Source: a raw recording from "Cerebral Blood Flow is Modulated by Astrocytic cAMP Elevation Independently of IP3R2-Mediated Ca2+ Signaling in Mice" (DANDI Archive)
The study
Astrocytes wrap the brain's blood vessels. The authors express bPAC, a bacterial enzyme that makes cAMP under blue light, in mouse cortical astrocytes by AAV, and ask whether raised cAMP changes vessel diameter and whether calcium release through IP3R2 is needed.

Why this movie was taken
It is one of many recordings; IP3R2 knockouts and startle or whisker stimulation serve as comparisons. It was not chosen for what it shows and may be uneventful. This is an awake male IP3R2 wild-type mouse, 20 weeks, with bPAC. Somatosensory cortex is seen from above with a one-photon macroscope. Left: red astrocyte calcium indicator (brighter when calcium rises); vessels are dark, single cells not resolved. Right: smoothed change from the first 14 s, black -20% to white +20%, mid-grey none. Blue light is on from 14.2 to 15.2 s; the even flash then is light leak. The clip is an excerpt, 0 to 89.4 s, 150 frames 0.6 s apart, each averaging three raw frames. Scale not recorded. Bleaching and motion are not corrected; blood volume, movement and bleaching also change brightness.

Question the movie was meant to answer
Does the astrocyte calcium signal or the appearance of the vessels change after the blue-light pulse, and if so when, where and in which direction?

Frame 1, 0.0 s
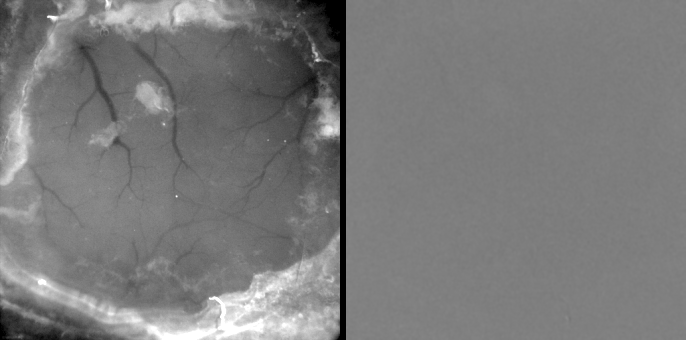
Astrocytes in this awake mouse's somatosensory cortex are at their baseline, before any light-driven cAMP. Their processes tile the tissue, and their endfeet sheathe the penetrating arterioles, capillaries and veins, placing them between neurons and blood supply. The calcium indicator makes the parenchyma glow as a pooled haze from many cells, while branching surface vessels stay dark because blood carries no indicator and haemoglobin absorbs light. Arteries and veins cannot be told apart securely here.

In astrocytes generally, noradrenaline and other transmitters act through Gq receptors to make IP3, which opens IP3R2 on the endoplasmic reticulum and releases calcium; Gs receptors instead raise cAMP. bPAC bypasses the receptors, so blue light should raise cAMP directly within the astrocytes that express it. The test is whether that shifts calcium in a mouse with intact IP3R2, or makes vessels widen or narrow. More blood would itself darken the tissue, so a dimmer signal need not mean less calcium.

For now the change map is nearly uniform mid-grey, including the enlarged region, so no patch of astrocytes stands out as active and no vessel outline betrays a diameter change. Since this frame belongs to the reference period, it shows only that the cortex is close to its own early average.

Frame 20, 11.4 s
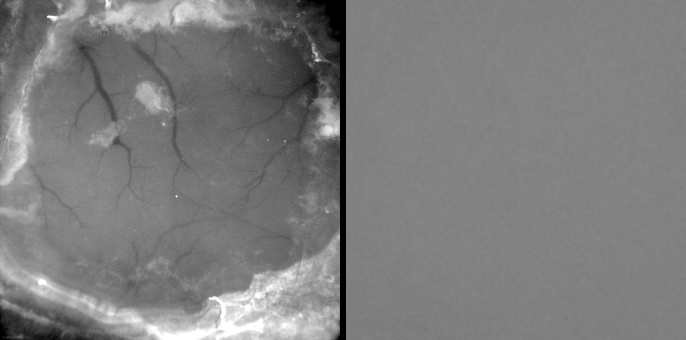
The astrocyte network stays at rest through these 11 seconds, still before the blue light, with no calcium event I can separate from small fluctuations. The pooled signal does not drift steadily but rises and falls every few seconds within about 1% of its average: low near 2 s, up by 5 s, low at 6 s and highest at 9 s. The whole cortex moves together, without a focus, travelling front or vessel outline, although the swings are somewhat larger in the lower cortex than in the upper cortex and smallest in the bright bone. The surface vessels keep their paths and apparent widths.

In awake mice, startle or locomotion releases noradrenaline from the locus coeruleus and typically raises astrocyte calcium across wide areas of cortex within seconds. Nothing that large appears here, so the animal was probably not strongly aroused, although behaviour is not shown. Because cortex moves more than bone, lamp variation is a poor explanation; small swings in blood volume or weak pooled calcium are likelier. Any response to cAMP must exceed this wander.

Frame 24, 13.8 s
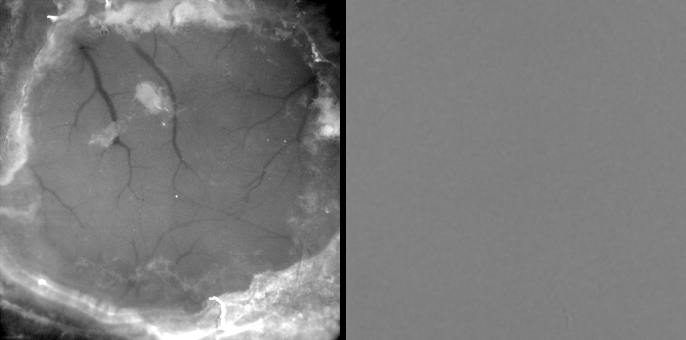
The astrocytes reach the eve of the light pulse still at rest, with no calcium event and no visible change in vessel width. The last small brightening, under half a percent at 11.4 s, reverses by 12 s, and the cortex then returns to its average and stays there, evenly. A lasting calcium rise would not vanish this way, so these remain small, reversible swings, probably in blood volume, although weak pooled calcium cannot be excluded.

This is the last sampled moment before blue light, so bPAC should be almost inactive; it has low activity in the dark, which can raise resting cAMP in some cells (PMC8522238), and any such leak would already be part of this baseline. The flat map offers a clean reference: neither an astrocyte calcium wave nor a vessel response is already under way that could later be mistaken for an effect of the pulse.

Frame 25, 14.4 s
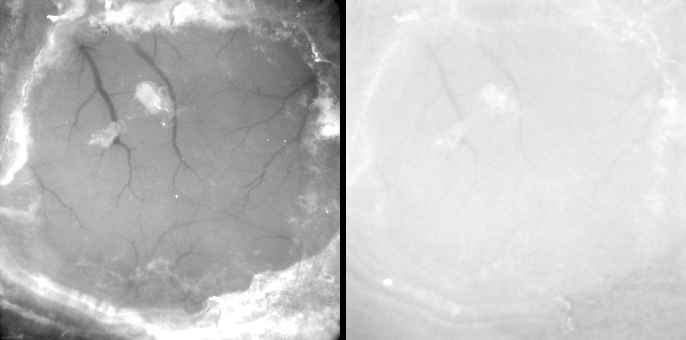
BPAC in the astrocytes is now under blue light, so cAMP should be starting to rise. From other work, its flavin-binding domain switches on quickly and its cyclase then converts ATP to cAMP; in neurons a brief flash drove a cAMP-gated current that peaked about 1.2 s later and took about 10 s to fall by half (PMC8522238). None of this is visible here: the indicator reports calcium, not cAMP.

The whole field brightens by roughly 16% in one step, but this is mostly light leak rather than astrocyte calcium, because the debris on the window gains as much as the cortex and the bone around it, where cortical astrocytes cannot be signalling, gains 12-17%.

The surface vessels show faintly in the change map because they gain about 1% less than the surrounding tissue, probably because haemoglobin absorbs much of the blue light and of any fluorescence it excites. Their widths and paths look unchanged, so this is no evidence of dilation. Any calcium or vessel response must be judged after the light goes off.

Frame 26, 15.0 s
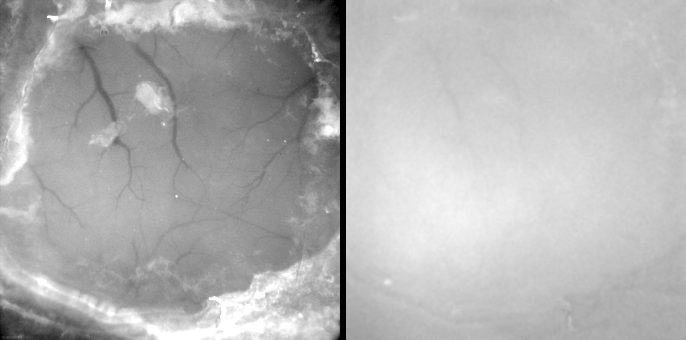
The indicator in the astrocytes has probably begun to brighten on top of the fading light leak, less than a second after blue light reached bPAC. The bone has fallen to about three-fifths of its flash level, which would leave roughly 10% of leak in the cortex, yet the lower cortex on one side stays near 17%. The excess fades smoothly away from that side to about 11% in the upper cortex, so residual leak alone does not explain it.

One possible route is cAMP, perhaps through PKA, making IP3R2 release stored calcium. However, mApple-based red indicators brighten directly under blue light (PMC3586699, PMC13167472). Which indicator was used here is not stated, so an optical step is at least as likely for a signal this fast. The broad gradient could reflect where bPAC, indicator or blue light is strongest, and single cells cannot be followed.

The surface vessels keep their apparent widths, and their outlines in the change map weaken as the leak fades, so no dilation or constriction is evident yet.

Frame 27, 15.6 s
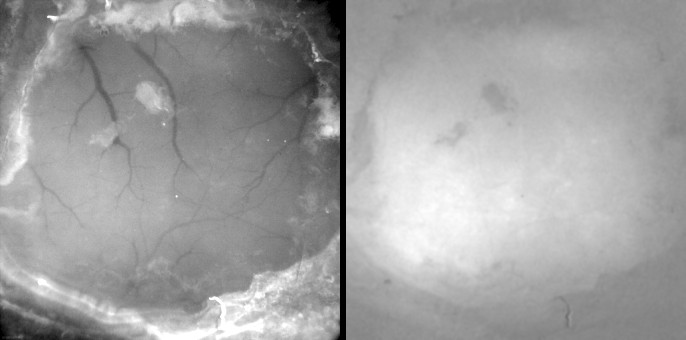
The cortex now separates from the light leak: with the pulse over, the bright bone falls to about 1-2% while the lower cortex that led before stays near 18%, the opposite side near 11% and the upper cortex near 7%. The debris over the cortex keeps 5-11%, part of it probably light from the tissue beneath. The whole window is raised at once without a travelling front, which fits many astrocytes changing together better than a wave passing from cell to cell.

The steep gradient may follow where indicator, bPAC or blue light is strongest. A signal that outlasts the light by under a second does not yet point to calcium release through IP3R2, because R-GECO1 brightened by blue light relaxes with a half-life of 0.6-0.9 s (PMC3586699) and would also be confined to expressing tissue. Growth over the next seconds would be harder to explain that way.

The dark vessel outlines have gone from the map and vessel widths look unchanged, so no dilation or constriction is visible yet.

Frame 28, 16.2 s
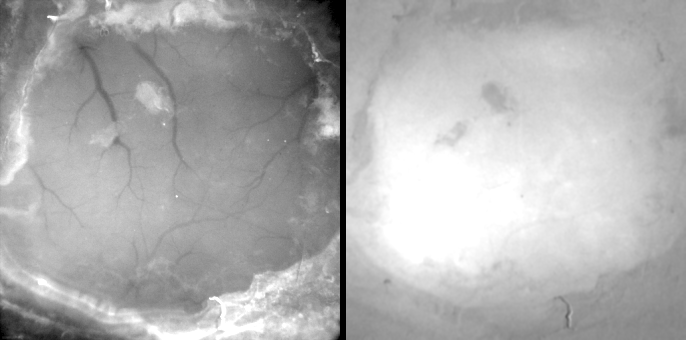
The astrocytes' pooled signal is still climbing about a second after the blue light ended. It grows by about 4% of baseline in every part of the cortex, while the bright bone gains 1-2%; the lower cortex that led before reaches about 21-22%, beyond the map's limit. This even increase differs from the steep gradient just after the light, so two processes probably overlap: a graded step, which may be largely optical, and a later, uniform rise. Leak would only vanish and light-brightened indicator should relax, so calcium release is a good reading of the growth.

It is not unique to IP3R2 or bPAC, however. In an IP3R2-knockout recording with the same pulse the signal also grew, by about 2%. The image starts to shift slightly here, so the mouse may be reacting to the flash. Startle raises astrocyte calcium without detectable cAMP (PMC6981284), and could contribute.

One lower surface vessel reappears faintly as a line that gains less than its surroundings, as expected where there are no astrocytes. Vessel widths look unchanged.

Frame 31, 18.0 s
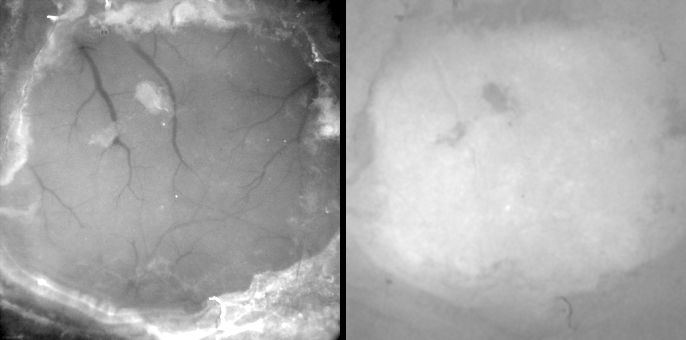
The astrocytes' pooled signal has passed its peak and is falling, less than three seconds after the pulse. The leading lower region peaks at 16.2 s, stays at or above the map's limit in part until 17.4 s and drops to about 16% by 18 s; the rest of the cortex peaks at about 16.8 s and declines less.

If this is calcium, release is losing to removal: SERCA pumps refill the endoplasmic reticulum and high calcium inhibits IP3R2, even if cAMP remains raised. More blood absorbing fluorescence could contribute; blue light on the cortex of awake mice lacking any opsin in astrocytes still widened arterioles for about 10 s, probably because they noticed it (PMC10487464).

A tiny focus in the lower cortex, invisible during the broad rise, appears at 17.4 s and stands more than 3% above its surroundings by 18 s. Because it starts later than the tissue around it, it is probably a local astrocyte calcium event.

Thin bright and paired lines along two surface vessels come with the largest image shift of the interval, between 16.8 and 17.4 s, so they mark movement rather than narrowing. No clear width change is visible.

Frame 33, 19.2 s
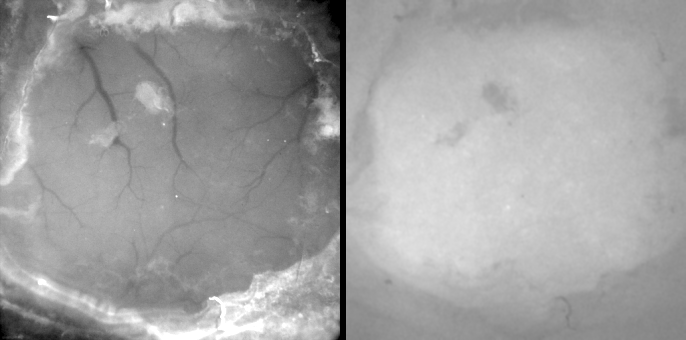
The astrocytes' pooled calcium signal keeps falling, four seconds after the light ended, but remains well above baseline. The lower cortex, on the side that led the rise, drops from about 16% to 14%, and the upper cortex from about 10% to 9%, so the gradient is reduced but still clear. No receding front is visible, which suggests that many astrocytes are clearing calcium in parallel, probably through SERCA and plasma-membrane pumps. cAMP could outlast this fall, since it must be degraded by phosphodiesterases; the indicator cannot show it.

The tiny focus stays in place and still stands almost 3% above its surroundings, fading only slowly from its maximum at 18.0-18.6 s. A static bright speck would show no such rise and fall on a map of relative change, so a local astrocyte event remains the better reading.

The paired lines along the surface vessels are gone by 18.6 s as the image settles, which confirms movement over narrowing. Both large vessels are left about half a percent lighter than their surroundings, so dilation is not evident, although more blood in unresolved vessels could still be contributing to the dimming.

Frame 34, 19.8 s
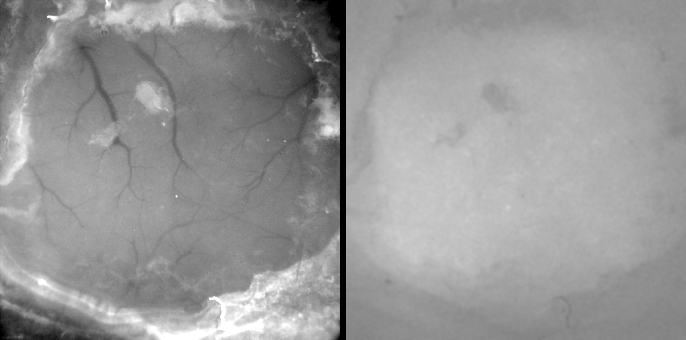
The astrocytes' pooled calcium signal drops again, and its fall has steepened after slowing. The lower cortex on the leading side goes from about 14% to 11% above baseline in 0.6 s, after losing only about 1% in the previous step, while the rest of the window loses 2-3%. The debris and bone change less, so the loss belongs mainly to the cortex.

Clearance by SERCA and plasma-membrane pumps alone would usually slow as calcium nears rest. A renewed steep fall therefore hints at a second process, perhaps blood volume rising in unresolved capillaries and arterioles and absorbing more fluorescence. In keeping with this, the two large vessels lose the slight lightness they had, returning to the tissue's level. One interval cannot separate these processes.

The surface vessels keep their apparent widths and no dark borders appear beside them, so dilation is not demonstrated. The tiny lower focus stays put and keeps fading relative to the cortex around it, as a local astrocyte event would while calcium is cleared.

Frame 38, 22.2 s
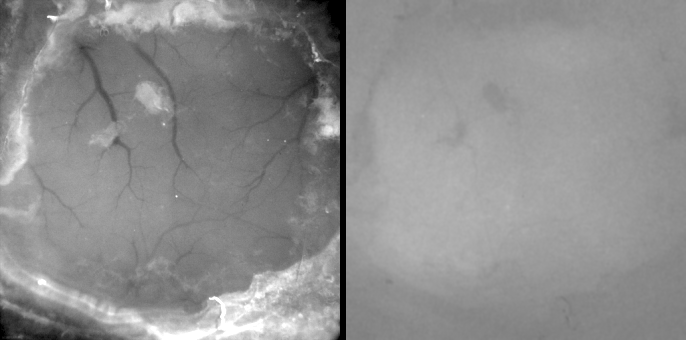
The astrocytes' pooled calcium signal keeps settling toward rest, but unevenly. The lower cortex on the leading side falls from about 11% to 7% above baseline over 2.4 s, with a drop to 9% by 20.4 s, a slight recovery through 21.6 s, then another drop. Slowing clearance fits pumps working on smaller amounts of calcium, and the interruptions suggest blood-volume swings laid over it.

Faint dark lines trace the surface vessel beneath the lower debris patch and its downstream branch at 20.4 s, fade by 21.6 s and return at 22.2 s. The dark lines come when the tissue dims and go when it recovers, as expected if these vessels, and unresolved ones nearby, briefly hold more absorbing blood. The image is now steady, so movement is a weaker explanation. The changes are only about half a percent, and vessel widths look unchanged.

The tiny lower focus fades smoothly in place, to less than half its maximum above the surrounding cortex, which fits a local astrocyte event ending over several seconds.

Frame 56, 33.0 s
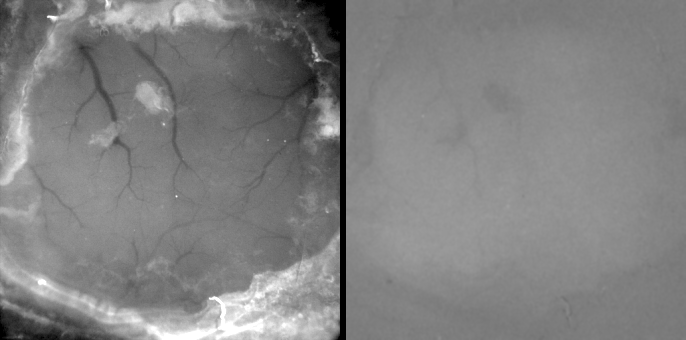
The astrocytes' pooled signal stops settling and swings repeatedly for about eight seconds before falling again. The lower cortex dips to 6% at 22.8 s, rises to 8% at 25.8 s, dips, climbs to about 9% at 28.8 s, dips, and is near 7% at 31.2 s; it then slides to 3.5% by 33.0 s. The rebound at 28.8 s involves the whole cortex and coincides with a small shift of the image, so the mouse probably moved, and arousal could have raised astrocyte calcium or moved blood out of the tissue. The tiny lower focus also brightens again at 29-32 s, which favours some new calcium release. Lasting cAMP might sustain such activity, but nothing here shows it.

The surface vessels swing with the tissue: dark lines follow both large vessels at the 22.8 s dip, light lines at 28-31 s while the cortex is bright, and darker lines return on the first vessel and its branch by 33.0 s. Since vessels full of blood darken both themselves and their surroundings, changing blood volume probably contributes to these swings and to the final fall. The bone also dims somewhat, so lamp change may add to it. No width change of the large vessels is plain.

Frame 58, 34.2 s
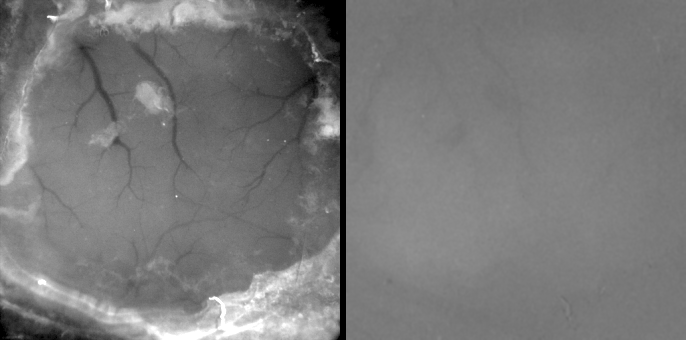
The cortex has lost nearly all of its remaining excess signal, probably because more blood is absorbing fluorescence while astrocyte calcium is still low or falling. The map drops by about 2% in 1.2 s. Only the lower cortex that led the rise keeps 1-2%, and the upper cortex on the opposite side dips about 1% below zero. Calcium simply settling should fall most where the response was strongest, yet this loss is as large elsewhere, which points to something added on top. The bone dims slightly too, so a lamp change remains possible.

A dark line follows the second large vessel, beside the upper debris patch, at 33.6 s and is still present lower along it at 34.2 s, as widening or more blood would produce. The line along the first vessel is strongest at 33.6 s and weakens by 34.2 s. All of these differ from their surroundings by less than 1%, so they suggest a brief gain in blood rather than a proven dilation. In the direct view, the large vessels' widths look unchanged.

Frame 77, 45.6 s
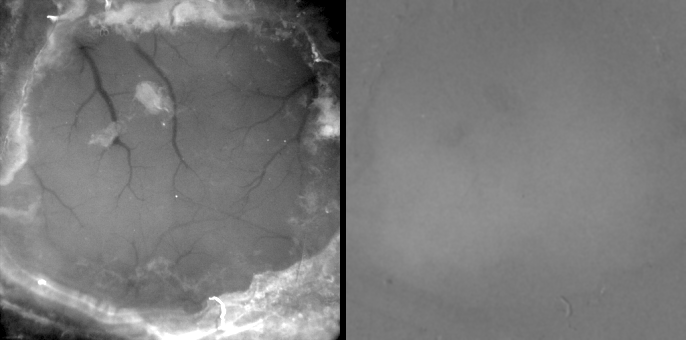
The astrocytes' pooled signal recovers from its dip, so the loss at 33-34 s was temporary. The lower cortex climbs from about 1.5% to 3.4% above baseline at 36.0 s, then keeps swinging every two to three seconds between 1-2% and 3-4%, highest at 40.2 s, before settling around 1-2% by 45.6 s. The bone and debris patches change less, so lamp drift alone does not explain this. The dark line beside the second large vessel is gone by 36.0 s. The vessels darken slightly when the tissue dims and lighten when it brightens, so swings in blood volume are likely, although they are quicker than the roughly ten-second cycles of typical vasomotion (PMC11023696). Small calcium changes could add to them.

The first vessel's lower branch behaves differently. Its lower stretch, beyond a side twig, keeps growing darker and broader: the shadow it casts is about a quarter larger by 42-45 s than before the pulse and about a tenth wider, while the trunk barely changes. This thin vessel has probably widened, perhaps as a slow response after the pulse, but one stretch cannot say why.

The remaining tissue excess still favours the lower cortex that led the response, but it is no larger than the ongoing fluctuations.

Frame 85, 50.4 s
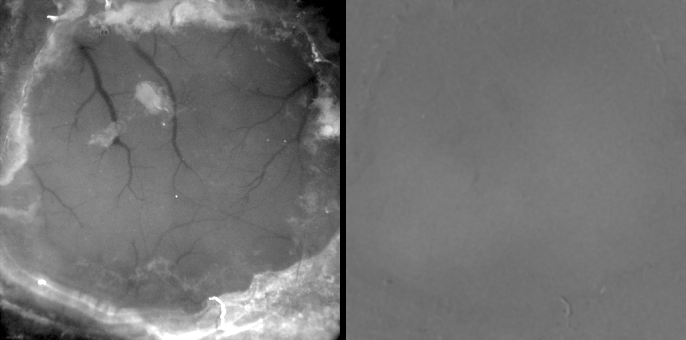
The astrocytes' pooled signal slips the rest of the way to its early average, leaving no clear calcium elevation 35 s after the blue light. After a slight upward flicker at 46.2 s, the lower cortex loses about 3% by 48.6 s, edges up at 49.8 s and falls again by 50.4 s, ending just below baseline. The upper cortex lies 2-3% below its average. The steps are similar in size to the swings of the last 15 s, so they do not mark a new astrocyte event. The bone and debris are also 2-3% below their early average, so bleaching or lamp drift contributes to the downward trend, and could hide a small calcium remnant.

The trunks of both large vessels lighten briefly at 49.8 s, as the tissue brightens, and lose this by 50.4 s, consistent with a short dip in blood volume. The first vessel's lower branch weakens as a dark line only at that moment. Its lower stretch stays about a quarter darker than before the pulse, so it probably remains widened; the large vessels show no sustained change.

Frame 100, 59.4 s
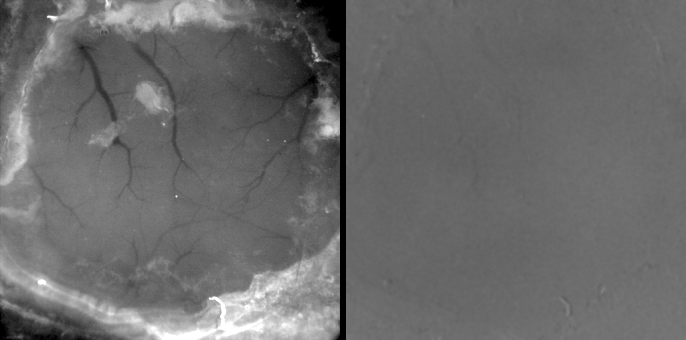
The astrocytes show no sustained new calcium rise, and the cortex ends this interval about 4% dimmer than its early average. The lower cortex brightens by 1-2% at 51.6 s and loses this by 53.4 s, then changes little until a broader drop of about 2% by 59.4 s. That drop erases the gradient favouring the region that led the response, so any calcium left there is no longer distinguishable. The debris and the upper bone are now also about 4% down, as much as the cortex, so bleaching or lamp drift probably accounts for much of the decline.

At 51.6 s a faint light line follows an upper vessel, whereas at 53.4 and 59.4 s dark lines trace the first vessel and its lower branch as the tissue dims. This pairing resembles 29-34 s and fits swings in blood volume, with fuller vessels absorbing more light.

The lower stretch of the first vessel's branch remains the exception. It is still about a quarter to a third darker than before the pulse, and more than a tenth wider, whether the trunk is light or dark. That local widening has now lasted some 15-20 s, while the large vessels keep their widths.

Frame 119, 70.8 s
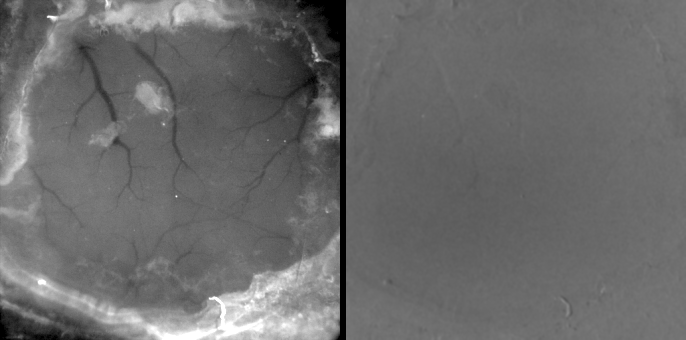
The astrocytes' pooled signal sits below its early average, and the gradient has reversed: the lower cortex that led the response is about 5% down, the upper cortex about 3.5%. Calcium there could be undershooting rest, but faster bleaching where blue light or illumination was strongest would look the same. No sustained calcium rise is visible.

The tissue makes one clear swing, with the vessels. From 66 to 68.4 s the whole window brightens, by up to 2%, then loses it by 69.6 s. Both large vessels become lighter than their surroundings over the same seconds, more clearly than before, and fade together with the tissue. Single continuous lines suggest brief narrowing or less blood. The image shifts slightly at 66.6 s and the margin outside the window brightens too, so the mouse may have moved, and stray light contributes. The vessels nevertheless gain more light than the tissue beside them, which an even veil of stray light cannot do.

The first vessel's lower branch stays dark through most of this. The large vessels' apparent widths are unchanged, and this late, transient swing cannot be tied to the pulse.

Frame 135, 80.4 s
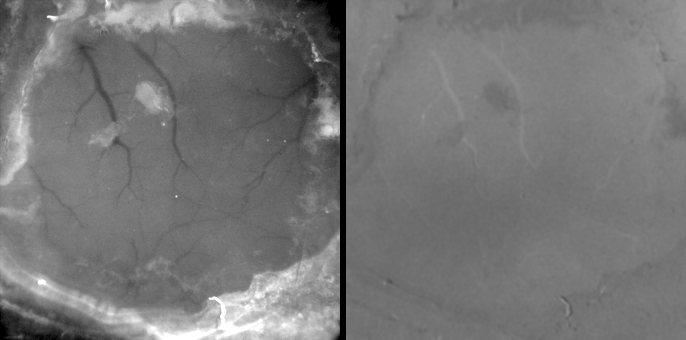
The vessels give a strong late change, probably brief narrowing or less blood, more than 60 s after the pulse. The two large upper vessels lighten at 73.8 s, fade by 75.6 s, then strengthen through 78.6 s to 80.4 s. By then finer vessels across the window join, and the upper part of the first vessel's lower branch has turned from dark to light.

The tissue follows. It brightens around 74-75 s and again between 78.6 and 80.4 s, when the upper cortex gains 2-3% and regains its early average, while the lower cortex that led the response gains about 1.5% and stays below. Less absorbing blood would lift vessels and tissue together. Arousal could do this through noradrenaline, which can constrict vessels and raise astrocyte calcium, but behaviour is not shown.

The debris and the dim margin outside the window brighten too, so some stray light or movement is included. However, the large vessels gain more light than the tissue beside them, whereas stray light would add equally to both, so part of the change is probably vascular. A calcium rise is not secure. The large vessels become paler rather than clearly thinner.

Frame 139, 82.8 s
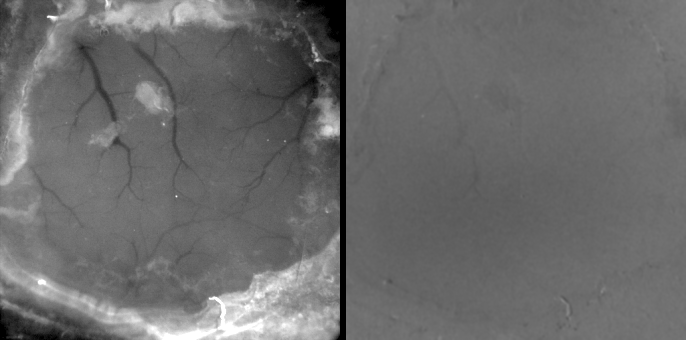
The vessels reverse their late change, probably relaxing and refilling with blood after the brief narrowing or blood loss I suggested. The light lines on both large upper vessels persist through 81.6 s and weaken by 82.2 s, when the first vessel's lower branch is already dark. By 82.8 s that vessel's trunk and branches are darker than their surroundings, while the second vessel has only faded to near neutral.

The cortex dims by roughly 3% over the same 1-2 s, with the bone and debris changing less, as expected if blood absorbs more fluorescence. Loss of stray light would simply return the vessels to neutral, so the dark overshoot in one vessel favours a vascular change, although refocusing or movement could also sharpen dark vessels.

Unequal responses may mean the first vessel is an artery, but that is a guess. Swings like this resemble slow vasomotion, not a delayed cAMP effect, and no new astrocyte calcium rise is visible. Widths still look unchanged directly.

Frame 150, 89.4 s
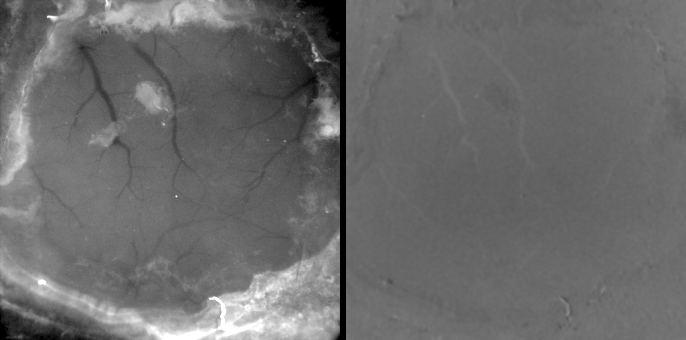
The astrocytes stay without a detectable calcium rise to the end of the excerpt. The cortex holds 4-6% below its early average, consistent with bleaching or slow lamp change, and most so where the response had been strongest.

The vessels lighten again on the map, but unsteadily: both large upper vessels are light at 85.2 s, weaken by 86.4 s, return at 87.0 s, fade by 88.2 s and are clearest at 89.4 s, when the first vessel's branch and a vessel on the far side join. The tissue rises and falls with them by about 1%, as it has since the response decayed, so shared swings in blood volume remain the likeliest cause, with small movements adding some flicker. The swings are irregular and sometimes quicker than typical ten-second vasomotion. The large vessels' widths are unchanged.

Overall, a broad signal rise followed the pulse, peaked within about two seconds, and decayed unevenly over tens of seconds, probably astrocyte calcium with a substantial optical contribution. The large vessels show no sustained response. Only the lower stretch of the first vessel's branch stayed darker and wider than before the pulse, still by about a fifth in its shadow, and that isolated change cannot be assigned to cAMP.

